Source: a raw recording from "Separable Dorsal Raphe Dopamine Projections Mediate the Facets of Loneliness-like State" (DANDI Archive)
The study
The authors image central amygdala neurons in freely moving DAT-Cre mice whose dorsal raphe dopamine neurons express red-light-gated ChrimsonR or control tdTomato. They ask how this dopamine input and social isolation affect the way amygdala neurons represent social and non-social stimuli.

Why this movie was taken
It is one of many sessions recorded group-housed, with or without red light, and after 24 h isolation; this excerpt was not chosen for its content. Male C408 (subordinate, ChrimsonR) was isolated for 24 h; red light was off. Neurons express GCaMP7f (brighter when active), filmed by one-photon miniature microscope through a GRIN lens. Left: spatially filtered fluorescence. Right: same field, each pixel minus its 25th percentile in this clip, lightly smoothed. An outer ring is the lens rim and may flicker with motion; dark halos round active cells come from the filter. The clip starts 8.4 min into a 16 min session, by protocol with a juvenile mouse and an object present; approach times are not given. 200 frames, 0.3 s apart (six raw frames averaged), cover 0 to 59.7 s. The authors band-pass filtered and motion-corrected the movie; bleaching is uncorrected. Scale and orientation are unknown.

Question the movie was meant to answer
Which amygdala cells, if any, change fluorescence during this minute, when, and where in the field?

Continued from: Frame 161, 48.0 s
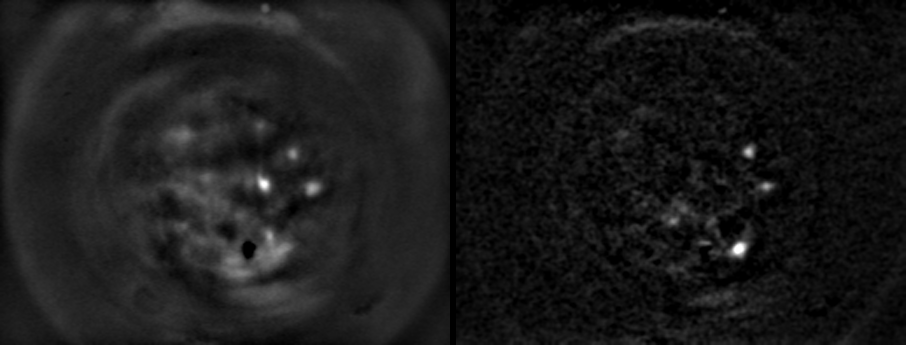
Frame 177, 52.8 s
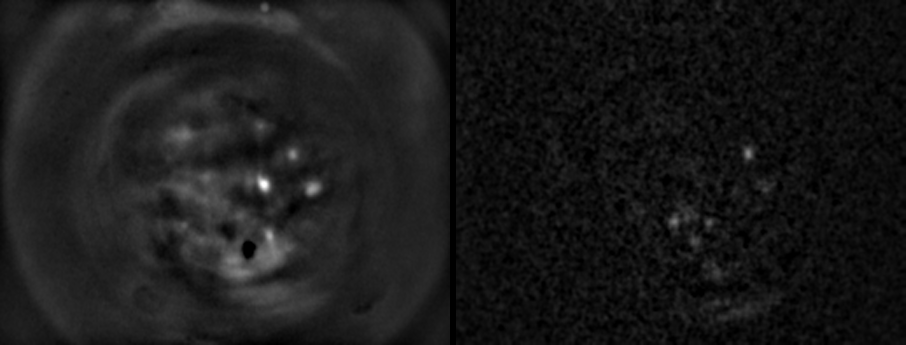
The neuron beside the dark spot has ended its burst and cleared most of its calcium. It climbs until 48.6 to 48.9 s, so spiking probably continued after onset, then falls by about 40% by 49.5 s, and its compact core is gone by 50.4 s. A curved band then runs from its position around the dark spot's edge and fades through 51.9 s. The rim is quiet at 50.4 s, so a neighbouring cell or slower-clearing neurite fits, although a focus shift of the bright tissue there remains possible. A similar core-then-band sequence occurred near 8 s.

The inner lobe of the two-lobed source strengthens again at 48.9 s with two small neighbours, suggesting renewed spiking; the surrounding haze strengthens with the rim and may be motion. At 51.9 s a compact spot appears at the dark spot's near edge, probably a brief transient, and is faint by 52.8 s.

The larger side cell is almost at baseline, while the smaller one dims but stays raised, perhaps through sparse spiking. The central neuron remains at resting fluorescence.

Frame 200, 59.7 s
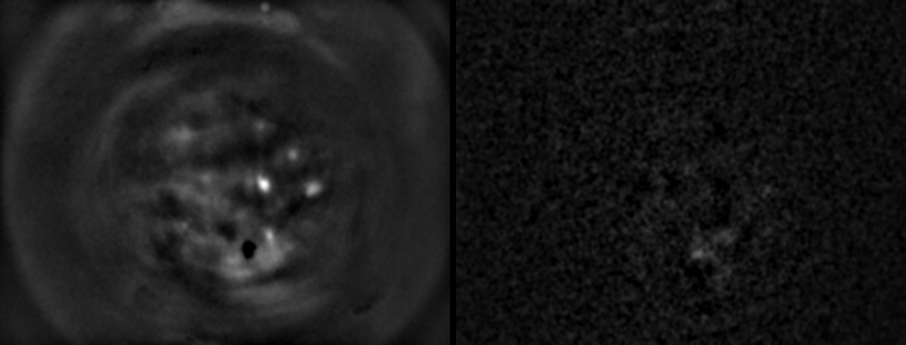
The amygdala circuit fires one last small cluster and then falls nearly silent as the minute ends. The second far-side neuron, in the same place as its bursts at 14.4 and 30.6 s, is quiet at 54.0 s and intense by 55.2 s. Three other sources brighten with it or one frame later, at 55.2 to 55.8 s: the spot at the dark spot's near edge that fired at 51.9 s, a spot joined to the neuron by a thin strand, and a faint patch far from the dark spot. Shared input could explain this, though chance overlap is possible. A fan extends toward the central neuron and, like the strand, is gone by 56.4 s while the cell stays raised. Such processes fade faster than the cell again, as thin dendrites would, though a filter effect remains possible. The neuron nears baseline by 57.3 s.

The two-lobed source's remnant fades by 55.2 s. The smaller side cell nears baseline by 57.3 s, so its long spiking has probably ended; the larger one rises weakly at 55.2 to 56.4 s. A cell beside the central neuron fires at 58.5 s and clears by 59.7 s. The distant patch rises before the rim flicker at 56.4 s and fades over about 2 to 3 s, so it is probably a weak transient. The last signal overlaps the dark spot's edge and could be neurites or displacement. The central neuron stays at rest.

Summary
Central amygdala neurons are largely GABAergic and inhibit one another. Spikes admit calcium, which brightens GCaMP7f, and fluorescence falls as calcium clears. With red light off, ChrimsonR was not driving the raphe input, so this is the isolated male's own activity.

For the first 37 s, firing was sparse. The central neuron stayed raised until about 22 s, then was only weakly raised at times. Two separate neurons on the far side of the field fired at different times: the first near 3.0 and 22.8 s, the second near 14.4, 30.6, 32.4, 35.4 and, later, 55.2 s. A source beside the dark spot fired at 7.2 s and again at 30.3 s, with a second patch nearby at about 11 s. A small cell outside the side pair fired at 18.6 and 35.7 s.

At 37.8 to 38.1 s several sources brightened almost together, probably through shared excitation. A changing set followed: a compact cell burst repeatedly, while a two-lobed source and the smaller side cell stayed active for many seconds. The larger side cell burst at 43.2 s, peaked at 43.5 s and cleared over several seconds, and a cell by the dark spot fired at 48.0 s. By 59.7 s the network was nearly quiet.

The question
The movie answers this partly. Clear changes occur in the central neuron (0 to 22 s), the two far-side neurons (times above), the source beside the dark spot (7.2, 30.3 and 38.1 s), the neuron at the dark spot's edge facing the side pair (37.8 and 48.0 s, same place, probably one cell), the compact cell between that spot and the central neuron (38.1 to about 47 s), the two-lobed source (38.4 to about 54 s), the smaller side cell (38.7 to 57 s) and the larger side cell (43.2 to about 48 s). Briefer changes occur in the cell outside the side pair (18.6 and 35.7 s), in a source against the dark spot (44.7 s) and in three different cells beside the central neuron (38.1, 45.9 and 58.5 s). A bar near the lens edge (22.8 s) decays like a calcium transient.

The arcs beyond the dark spot at 40.5 and 43.2 s are probably displacement, and signals overlapping the spot at 20.4 and 59.7 s may be. Exact cell number remains uncertain, and without approach times nothing can be tied to juvenile or object.

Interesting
1. Cells differed in firing duration: the far-side neurons fired brief bursts, while the central neuron and smaller side cell stayed raised for about 20 s. The two far-side neurons, about five cell widths apart, never burst together in this minute. This could reflect different cell types or inputs. I am fairly sure of the difference, not its cause. Cell-type-specific GCaMP and slice recordings could test it.

2. Fine processes appeared with bursts and faded before the compact sources (3.0, 14.4, 39.0, 42.0, 43.2, 55.2 s). They could be dendrites clearing calcium quickly. The second far-side neuron's strand was clear at 30.6 s but only faint in its larger burst at 32.1 s, which a simple filter halo would not predict. Confidence is moderate, because filter halos may still contribute. Unfiltered data and sparse two-photon imaging would test this.

3. The 38 s recruitment began after the central neuron's long activity had ended, and neither far-side neuron clearly joined. This could mark a shift between ensembles, by shared input or released inhibition. Recruitment is fairly secure; the mechanism is a guess, and it happened once. Extracted traces across the whole session, aligned to behaviour and head motion, would show whether it recurs, and silencing candidate inputs would test cause.

